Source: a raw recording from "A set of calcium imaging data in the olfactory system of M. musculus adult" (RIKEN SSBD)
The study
In vivo two-photon GCaMP imaging at several levels of the adult mouse olfactory system (sensory neuron cell bodies, their axon terminals in glomeruli, mitral/tufted cells), comparing activity during different nasal airflows and during odors at several dilutions.

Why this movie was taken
It is one recording of that collection, with benzaldehyde 1:10000 under continuous nasal airflow instead of sniff pulses; a companion uses periodic airflow (one artificial sniff per 0.6 s). Odor, dilution and airflow are inferred from file labels, as is the target: mitral/tufted cells, probably dendrites in glomeruli. GCaMP variant is not recorded. Both panels show the same 509 x 24 µm strip (0.66 µm per pixel). Top, gray: fluorescence, brighter with more calcium. Bottom: dF/F against the mean of 41-46 s; black no change, red +30%, yellow +80%, white +150% or more, blue -25%, cyan -50%; blurred by 4 µm. Frames are 0.106 s apart, each the mean of 3 scans, covering 41.0-60.8 s of 315 s. Odor onset, first of six presentations, is put at about 48 s, inferred from signals in sampled trials of the series, not recorded; the odor may be pulsed. No motion or bleaching correction.

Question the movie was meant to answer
Does fluorescence in the strip change around the presumed odor time under continuous airflow, and if so where, when and in which direction?

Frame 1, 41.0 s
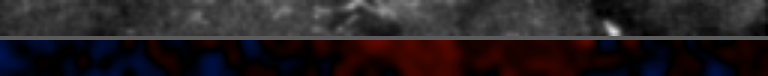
The strip probably crosses the glomerular layer of the olfactory bulb, where sensory axons expressing the same odorant receptor converge on the apical dendritic tufts of mitral and tufted cells. Glutamate from those axons depolarizes the tufts, calcium enters, and GCaMP brightens; local periglomerular and short-axon cells provide inhibition that can limit or reverse the response. Receptor neurons in mice are also known to respond to the mechanical force of airflow, so continuous flow may itself provide drive, without the sniff-by-sniff modulation of pulsed air. The experiment asks how dilute benzaldehyde alters activity on that background.

About 7 s before the presumed odor onset, the network is in its pre-odor state but not uniformly quiet. The baseline fluorescence is finely textured, as expected of dendritic neuropil, with a compact bright structure, possibly a soma or thick dendrite, beside a dark gap that could be a vessel. A central stretch sits modestly above its own 41–46 s mean, strongest over roughly 80 µm, about the width of one glomerulus, while the flanks scatter around zero. Coordinated ongoing activity in one or two glomeruli could produce this, but a slight tissue shift could too, and a single frame cannot separate them.

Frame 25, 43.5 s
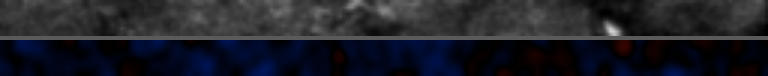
Ongoing activity is rising and falling in glomerulus-sized compartments before the odor, with no lasting change. The central elevation at 41.0 s was transient: it persists at 41.4 s, is gone by 41.8 s, returns briefly at 42.1 s and then reverses at about 42.5–42.6 s to roughly 12% below its mean, the deepest dip of this interval. By 43.5 s most of the strip lies slightly below its mean.

Two neighboring stretches, each about 85–90 µm wide, behave as separate units. At 42.7 s, as the first is still recovering from that dip, its neighbor toward the bright structure rises by about 9%, and at 43.1 s they have swapped, with a sharp border between them. Mitral and tufted dendrites within one glomerulus share receptor input and are coupled to each other, so they probably fluctuate together, independently of the next glomerulus. Opposite signs with the bright structure in place make a tissue shift less likely here; lateral inhibition could contribute, but two moments cannot show it.

The strip-wide rise at 41.4 s and dip at 41.8 s are less specific, and could be shared drive or slight focal movement. Any odor response must exceed or outlast these fluctuations.

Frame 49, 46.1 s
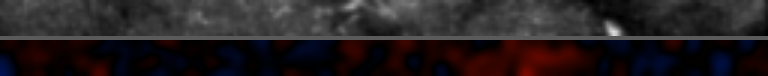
The two neighboring compartments are still fluctuating before the odor, but now they sometimes move together. At 44.4 s both fall by about 6–8%, over about 170 µm ending near the dark gap beside the bright structure, while the tissue on either side stays near its mean. They recover at different times: the compartment beside the bright structure is already above its mean a tenth of a second later and reaches about +10% by 44.7 s, while both are up by about 7% at 44.9–45.0 s. By 45.2 s that is gone. At 46.1 s mainly the compartment next to the bright structure rises again, by about 7%.

So these compartments are not fully independent, as I suggested earlier. Shared receptor drive under steady airflow, or local interneurons linking neighboring glomeruli, could make them rise and fall together, with each glomerulus's own input separating them at other times. The shared dip and recovery take only about 0.2–0.3 s, fast for calcium clearance but possible with a quick GCaMP. Confinement to the same borders favors activity, though local focal movement remains possible.

The 46.1 s rise precedes the presumed odor by about 2 s and is no larger than the one at 44.7 s, so it is probably another spontaneous fluctuation.

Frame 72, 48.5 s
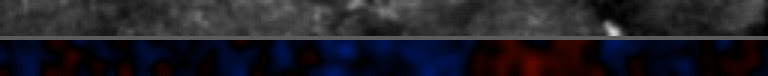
The two neighboring compartments are again separating, but nothing yet stands out as an odor response. The 46.1 s rise beside the bright structure was gone by 46.5 s, supporting the reading that it was spontaneous. At 46.9 s much of the central strip rises. By 47.4 s the elevation remains mainly in the farther compartment, which then falls below its mean at 47.7 s.

At 48.5 s, about half a second after the presumed onset, the compartment beside the bright structure is up while its neighbor and much of the remaining strip are down, with a sharp border where it lay at 47.4 s. Benzaldehyde exciting one glomerulus while short-axon and periglomerular cells suppress its surroundings could give this pattern. But the same opposition appeared at 43.1 s, and this rise is no larger than the one at 46.1 s, so ongoing activity explains it equally well. The recurring border supports separate glomerular units; only persistence or growth would point to the odor.

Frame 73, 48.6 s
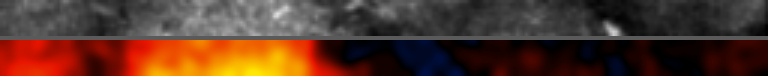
Calcium surges in a part of the strip that had stayed fairly quiet, the first event far larger than the ongoing fluctuations. Within one frame, about 0.1 s, a stretch roughly 120 µm wide goes from near its mean to about +35–70%, and a second stretch at the strip's far end rises by about 25–30%, with a weaker zone between them. The raw fluorescence brightens too, while the bright structure stays in place, so tissue movement is unlikely.

Such a steep, broad rise suggests that receptor axons released glutamate nearly synchronously, depolarizing many mitral/tufted tufts in one or two glomeruli. Benzaldehyde is the probable trigger, although the onset time was itself inferred from signals, and one event cannot exclude a spontaneous burst.

The two compartments that fluctuated earlier stay near their mean, with only slight patchy dips, too small to show lateral inhibition. The faint rise beside the bright structure hardly changes, at about +4–5%, while the broad stretch multiplies its signal, so that rise was not part of this surge and was probably ongoing activity.

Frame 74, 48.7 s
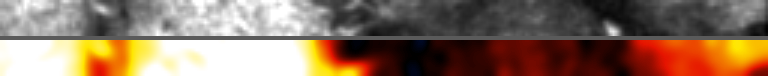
Calcium entry is still accelerating in the two responding stretches, and a third unit has now joined. Within about 0.1 s, both stretches climb from roughly +25–70% to +150% or more, the top of the scale, so their true peak is hidden. The weaker zone between them, about 25–30 µm wide, reaches only about +40–90%, so they are probably two glomeruli with a border between them, the border's rise coming partly from out-of-focus light.

Beyond the bright structure, tissue that was near baseline at 48.6 s rises by about 30–70% over roughly 90 µm. Odor-evoked calcium onsets are known to differ between glomeruli by up to about 150 ms while cells of one glomerulus stay closely aligned (PMC6397951), which could explain this lag; a weaker input may contribute, although a smaller signal also crosses threshold later.

Of the two compartments between these responders, the one beside the bright structure rises by about 10% and its neighbor stays near baseline, with no suppression. This selective recruitment strengthens the case for benzaldehyde, since no earlier fluctuation approached this size or pattern.

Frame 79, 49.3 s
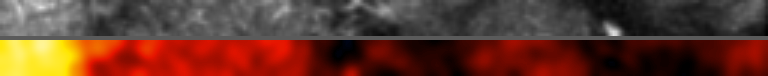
A fourth unit fires late, then the whole response collapses. The compartment beside the bright structure jumps from about +10% at 48.7 s to +40% at 48.8 s, peaks near +80% at 48.9 s, and falls to about +15% by 49.3 s. Its brightening fills a rounded outline about 90 µm wide, as expected of one glomerulus. I counted it as unrecruited at 48.7 s; it was simply later. Its steep rise argues against a weak signal merely crossing threshold late, so weaker receptor affinity or slower local drive is likelier.

Its neighbor stays near baseline, with dips too small to show suppression.

The broad early responder falls from near +150% at 48.8 s to about +25% at 49.3 s, and the unit beyond the bright structure from about +65% to +10%, while the far-end stretch holds until 49.0 s and is still near +95%. Calcium thus falls within half a second despite continuous airflow. Receptor drive probably dropped, through a brief odor pulse, adaptation or presynaptic inhibition; feedback from periglomerular cells could also contribute.

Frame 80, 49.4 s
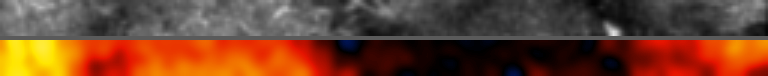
A second burst of calcium entry begins in the glomerular units before the first has fully decayed, so the fall at 49.3 s was a trough, not the end of the response. In about 0.1 s the broad early responder climbs from about +25% to +30–55%, and the unit beyond the bright structure from 0–20% to +20–50%. The far-end stretch is still losing calcium, from about +95% to +75%, so it has not yet joined. The bright structure stays put and the units between the responders do not rise, so activity is likelier than movement.

The unit beside the bright structure keeps falling to near baseline. It also lagged last time, so it may simply not have fired yet; the few dips are too small to show inhibition.

This rebound, about 0.7 s after the first surge, makes lasting adaptation or inhibition a poor explanation for the trough. Repeated odor pulses, breathing-related drive or rhythmic bulb circuitry could restart the receptor input or dendritic firing; one repeat cannot separate them.

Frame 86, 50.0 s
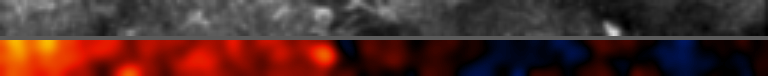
The glomerular units fire a second burst in much the same order as the first, so the sequence probably belongs to the circuit or its receptor input. By 49.5 s the broad early responder and far-end unit again reach +150% or more, and the unit beyond the bright structure about +65%. The unit beside the bright structure lags about 0.1 s, filling its rounded outline at 49.6 s. It peaks at only about +55%, against +80% before, perhaps through adaptation or local inhibition, while its neighbor stays near baseline.

Decay also differs by unit. The late unit and the one beyond the bright structure are back near baseline by 49.9–50.0 s, while the broad responder keeps about +20% and the far end about +45% at 50.0 s, so input probably lasts longer there. A round, roughly 12 µm profile at the broad responder's edge outlasts nearby neuropil. It may be a tufted or periglomerular cell body, where calcium clears more slowly than in thin dendrites.

The two bursts begin about 0.7 s apart, and the late unit's peaks are about 0.6 s apart, which fits odor pulses or rhythmic drive. The responding units showed no such rhythm before the odor, so steady breathing drive alone is a weaker explanation. The slight dips at 50.0 s match pre-odor fluctuations, so they do not establish inhibition.

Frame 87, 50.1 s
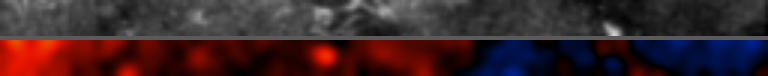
The responding glomeruli are between bursts again, and calcium has dropped further than in the first trough. In about 0.1 s the broad early responder falls from about +20% to +5–10%, and the far-end unit from about +45% to +25–30%, against about +25% and +95% at 49.3 s. Calcium is therefore not building up from burst to burst, so receptor drive probably fell away more completely this time, or inhibition ended it sooner.

The compact profile at the broad responder's edge still holds about +35–40% while the neuropil around it empties, which supports slower clearance in a cell body or thick dendrite.

The two units flanking the bright structure now dip by about 5%. Both have just fired, so post-burst inhibition or reduced ongoing drive could explain this, but dips this small also occurred before the odor. The quiet neighbor rises by about 10%, at the top of its pre-odor range. Its fine fibers brighten with it and keep the same pattern, so activity is likelier there than a tissue shift.

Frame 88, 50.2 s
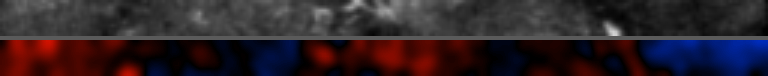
The responding glomeruli are still emptying of calcium, and no third burst has begun about 0.8 s after the second one started, close to the earlier interval. The far-end unit drops from about +25–30% to +10–20% in 0.1 s, and the broad early responder is now patchy around baseline. Pumps and exchangers in the dendrites are probably clearing calcium while receptor drive stays low. The next burst may simply be late, so this neither confirms nor rules out a regular rhythm.

The compact profile at the broad responder's edge has also faded, to about +20%, so its calcium clears more slowly than its surroundings but is not retained for long.

The units flanking the bright structure have separated: the nearer one returns to baseline, while the one beyond it sinks further, to about −10%, already below anything it showed before the odor. A post-burst suppression shared by both is therefore less likely. Local inhibition or lost ongoing drive could hold the second unit down. The quiet neighbor keeps its rise of about 10%, so the fall is not common to the whole strip.

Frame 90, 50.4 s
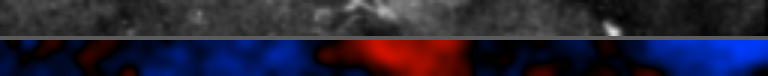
The strongly excited glomeruli now fall to or below their pre-odor level, while the neighbor that stayed quiet through both bursts gains calcium. Over 0.2 s the far-end unit drops from about +10–20% to near zero, and the broad early responder settles at roughly −10%. The unit beyond the bright structure sinks further, to about −15%, and to −20% or lower toward its outer side. Undershoot appearing in units that have just fired suggests that ongoing activity is suppressed, probably by local inhibition, adaptation or loss of airflow drive.

The quiet neighbor climbs steadily to about +20% over some 70 µm, with a sharp border, and its raw fluorescence brightens too. This is about twice its largest pre-odor rise. The unit beside the bright structure stays near baseline. The neighbor could be released from inhibition or receiving late, weak input. Its steady growth within its own borders favors activity over a focal shift, although a large spontaneous fluctuation remains possible.

No third burst has come about 1 s after the second began, weakening the case for a strict 0.7 s rhythm.

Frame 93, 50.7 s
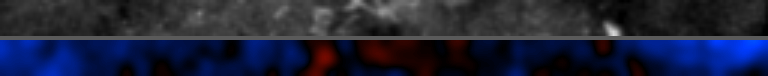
The three strongly excited glomerular units are now all below their pre-odor level, so the undershoot is outlasting the spontaneous dips seen before the odor. The far-end unit joins fully, slipping from near zero to about −13%. The unit beyond the bright structure stays near −15%, while the broad early responder eases from about −10% to −5% by 50.7 s. Loss of ongoing excitatory drive, or sustained local inhibition, fits better than calcium clearance alone, which should only return fluorescence to baseline. In other recordings, suppressed calcium in mitral/tufted dendrites was nearly always accompanied by reduced glutamate input (PMC8059884), which makes reduced drive the better guess.

The quiet neighbor's rise was brief: calcium falls from about +20% to half that in 0.1 s and is back near baseline by 50.7 s. Since the units around it stay suppressed, simple release from their inhibition is a weaker explanation; a spontaneous fluctuation or brief late input is likelier.

The compact profile at the broad responder's edge still stands at about +15% while its surroundings are below baseline, consistent with slower clearance. No third burst has come about 1.3 s after the second began.

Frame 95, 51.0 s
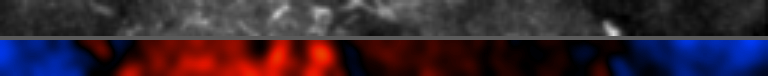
The broad early responder escapes its undershoot and gains calcium again, while the other two suppressed units do not. At 50.8–50.9 s its neuropil is returning to a patchy baseline. By 51.0 s it reaches about +10–30% across most of its width, ending at its usual border. The far-end unit, which surged with it in both bursts, stays near −14%, and the unit beyond the bright structure near −12%. Suppression is therefore released glomerulus by glomerulus, probably through each unit's own receptor input or local inhibition rather than one shared signal.

This may be a third burst starting, or a weaker rebound. It comes about 1.6 s after the second began, roughly twice the earlier interval, so a skipped cycle is possible but unproven.

The compact profile (about +40%), an elongated process and a fiber at the far-end border brighten together with the neuropil. They also brightened in the bursts, and fibers just outside the responder keep their contrast, so this is more likely calcium in cell bodies or thick dendrites than a change of focus.

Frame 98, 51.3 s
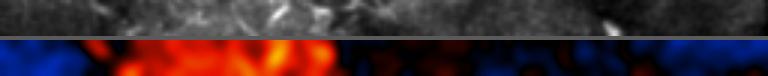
The broad early responder keeps gaining calcium, but slowly and alone, unlike the two bursts. Over 0.3 s its neuropil climbs from about +10–30% to +20–45%, and a pocket still near baseline at 51.0 s fills to about +20%. The earlier surges passed +150% within 0.2 s and recruited other glomeruli, so this looks less like a third synchronous burst than a gradual rebound, probably driven by weak, asynchronous receptor input or fading inhibition.

An elongated process within this unit rises most, to about +65–70%, and the compact profile nearby reaches about +55%. These could be thick dendrites or cell bodies of more strongly active cells. Since the neuropil fills up to the unit's borders while neighboring tissue does not change, activity explains this better than a focal shift.

The far-end unit remains near −12%, and the unit beyond the bright structure eases to about −6%, so it is already recovering. The quiet neighbor loses its small rise and flickers around baseline, so excitation stops at the responder's border.

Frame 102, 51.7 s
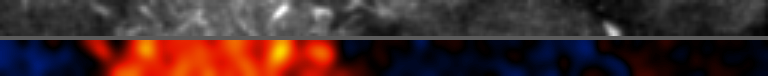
The glomerular units that fell below baseline after the bursts are now recovering at different rates, while the broad early responder holds a raised calcium level. The unit beyond the bright structure climbs from about −6% to a patchy baseline by 51.6 s, and the far-end unit eases from about −12% to −6%. Neither overshoots, so inhibition is probably fading, or weak ongoing drive returning, without new strong excitation.

The broad responder's neuropil rises only slightly and levels off at about +30–50%. Because dendrites would clear calcium within a few tenths of a second, as they did after both bursts, this plateau probably needs continuing, poorly synchronized input or firing. The elongated process reaches about +75%, and a second pocket near the far-end border rises to about +60%, later than the first. Individual cells or dendrites in this glomerulus therefore seem to be recruited at different times.

The quiet neighbor gains about 7% by 51.5 s and loses it by 51.7 s, within its earlier fluctuations.

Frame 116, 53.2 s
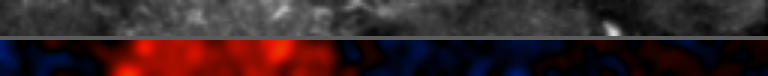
The broad early responder's sustained activity is winding down, while the surrounding glomeruli return to ongoing fluctuations. Its neuropil holds near +40% until about 52.3 s, then sinks steadily to about +20% by 53.2 s, still confined to the same borders. This one-second decline is much slower than the post-burst falls, so calcium clearance alone is unlikely to set the pace. Asynchronous receptor input or dendritic firing is probably waning gradually, without the synchronous surges of the two bursts.

The elongated process fades slightly from 51.9 s, while the pocket near the far-end border peaks at about +80% at 52.2 s. Individual cells or dendrites therefore probably peak on separate schedules, although all are falling together by 53.2 s.

The far-end unit recovers to a few percent below baseline. The quiet neighbor gains about 9% at 52.2 s, loses it by 52.5 s and dips about 6% near 52.8 s, while the unit beside the bright structure barely moves. Changes of this size were common before the odor, so local ongoing activity has probably resumed.

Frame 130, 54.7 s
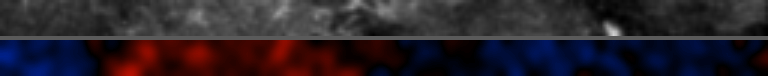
The broad early responder is still slowly losing calcium, and no new burst has come about 5 s after the second one. Its neuropil slips from about +17% to +10%, wavering on the way down with a small rise near 54.2 s, while the compact spots and the elongated process stay brighter, at about +20%. Receptor input or dendritic firing is probably fading across the glomerulus, with a few more active or slower-clearing cells or thick dendrites holding out longest.

The quiet neighbor dips by about 12% across most of its width at 53.4 s, largely recovers by 53.7 s and stands about 5% above baseline at 54.4 s. Units on either side do not follow, so this is probably its own ongoing activity pausing and resuming, as before the odor.

The far-end unit again drifts to about −7% by 54.7 s, and both units flanking the bright structure lie 3–5% below their means. Their earlier recovery was therefore not a stable return, though these shifts are close to the spontaneous range.

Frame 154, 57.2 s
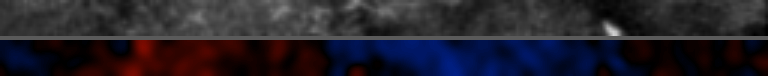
The two less responsive compartments, the quiet neighbor and the unit beside the bright structure, have resumed fluctuating as before the odor, but mostly below their pre-odor mean. Calcium in the quiet neighbor falls by about 12% at 55.0–55.1 s and partly recovers by 55.5 s, when the adjoining unit is lower, at about −9%. The neighbor is again the lower one at 55.9 s, drops to −12% at 56.6 s while the adjoining unit stays near its mean, and at 57.2 s both are down by about 7%. They are sometimes apart and sometimes together, without a fixed opposition, so largely separate glomerular inputs with some shared drive probably still operate.

The broad responder has declined to about +5–8%, with its border still sharp against the dips. Weak residual firing there could recruit interneurons that hold its neighbors down, but their dips do not track its level. Bleaching or slow drift could also lower them.

The far-end unit and the unit beyond the bright structure stay within a few percent of baseline. No third burst appears.

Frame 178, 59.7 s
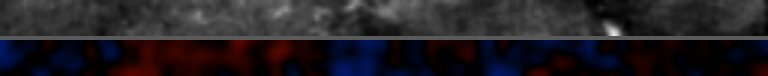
The two compartments between the strong responders are back in their pre-odor mode of ongoing activity, and no third burst has come about 10 s after the second. The quiet neighbor is about 6% low at 57.6 s while the unit beside the bright structure begins a rise to about +8% at 57.9 s; by 58.1 s the neighbor is at baseline as that unit dips by about 8%. The neighbor falls to about −11% at 58.9 s, and a tenth of a second later the unit beside the bright structure (−10%) and the one beyond it (−7%) are down too. That three adjacent units dip almost together suggests a brief loss of shared drive, or a slight tissue shift. Recovery is patchy, with another neighbor dip near 59.5 s, and all are close to baseline by 59.7 s. Such quick returns make bleaching or slow drift, which I raised at 57.2 s, a poor explanation for the dips, although a slow drift could still lower the average.

The broad responder holds near +5%, unaffected by those swings. So small a residue may be weak persistent firing, or a small lasting focal offset. The far-end unit stays close to baseline.

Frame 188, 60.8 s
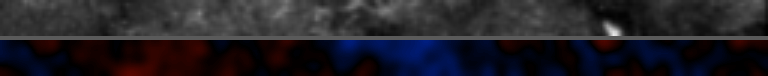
The unit beside the bright structure and the quiet neighbor end the movie still fluctuating separately, as before the odor. The first rises by about 9% at 60.1 s, with a sharp edge at the dark gap, fades by 60.3 s and dips about 4% below its mean at 60.5 s. The neighbor then falls to about −6% at 60.8 s, as the first returns near baseline. Such brief swings, much smaller than the bursts, probably reflect ongoing receptor drive and local inhibition rather than a delayed odor response.

The broad responder has lost almost all of its elevation, standing at about +1–5% and touching baseline at 60.4–60.5 s, while the far-end unit and the one beyond the bright structure sit a few percent low, within their earlier range.

Fluorescence therefore did change near the presumed onset: four units fired two bursts, three then undershot, and one rebounded for several seconds. Benzaldehyde is the likely cause, but one presentation without a known onset cannot confirm it; the five later ones could test whether the pattern repeats.

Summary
In a glomerulus, axons of receptor neurons sharing one receptor release glutamate onto mitral and tufted dendrites. The resulting calcium entry brightens GCaMP, and local interneurons can limit it. Before the presumed odor (41–48 s), two neighboring glomerulus-sized compartments rose and fell by up to about 10%, sometimes together, sometimes apart, while the later strong responders were nearly still. At 48.6–48.7 s, calcium surged to +150% or more in a broad unit and the far-end unit. A unit beyond the bright structure joined at 48.7 s, and the one beside it by 48.8–48.9 s. Calcium fell by 49.3 s, then the same units fired again at 49.4–49.6 s in nearly the same order. The quiet neighbor took no part in either burst but rose briefly to about +20% at 50.4 s. From about 50.2 to 51.0 s, the three earliest responders sank 10–15% below baseline, perhaps through lost airflow drive or inhibition. The broad unit then rebounded alone to about +30–50% (51.0–52.3 s) and declined to within a few percent of baseline by 60.8 s, when the middle compartments were fluctuating as before.

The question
Yes, partly answered. Fluorescence changed strongly just after the presumed onset, and the 48.7 s frame shows where: two units at or above +150%, a third at +30–70%, and little change in between. A fourth followed by 48.9 s. The direction was mainly upward, in two bursts (48.6–49.3 and 49.4–50.0 s). Decreases came later: 50.2 s shows the first clear one, about −10%, beyond the bright structure, deepening to −15% by 50.4 s. The 51.7 s frame shows the broad unit's rebound. Pre-odor changes were far smaller. Benzaldehyde as the cause is now more likely, because the companion recording of the same tissue under periodic airflow repeats the pattern near the same time: two bursts, the unit beside the bright structure late, undershoot in the same three units, and a rebound of the broad unit. Still, onset was inferred from signals and there is no odor-free control. Changes of a few percent remain uncertain, since they match spontaneous fluctuations and slow drift.

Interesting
Two bursts began about 0.7 s apart despite continuous airflow, and about 0.6 s apart, the sniff interval, under periodic airflow. Odor pulses, residual breathing drive or a bulb rhythm could explain this. I am confident of the bursts, but not of a rhythm: no third followed, and the responders showed no such rhythm before the odor. Recording odor valve, nasal pressure and respiration alongside all six presentations would test it.

The broad unit rebounded for several seconds while its former partner, the far-end unit, first stayed low. I am fairly sure this was activity: the neuropil filled to its borders, fibers just outside kept their contrast, and the companion shows a rebound in the same place, there rising with each sniff. Persisting receptor input is therefore a better guess than self-sustained firing. Receptor-terminal imaging would separate input from circuit effects.

The three units that undershot are those that follow the sniffs most strongly in the companion, while the two middle compartments follow weakly. Lost airflow drive could therefore explain the undershoot; other work finds that calcium suppression in these dendrites usually goes with reduced glutamate input (PMC8059884). The middle compartments fluctuated most under steady flow, yet not in consistent opposition, so mutual inhibition has no support here. Long odor-free recordings, with and without airflow, would test what drives them.

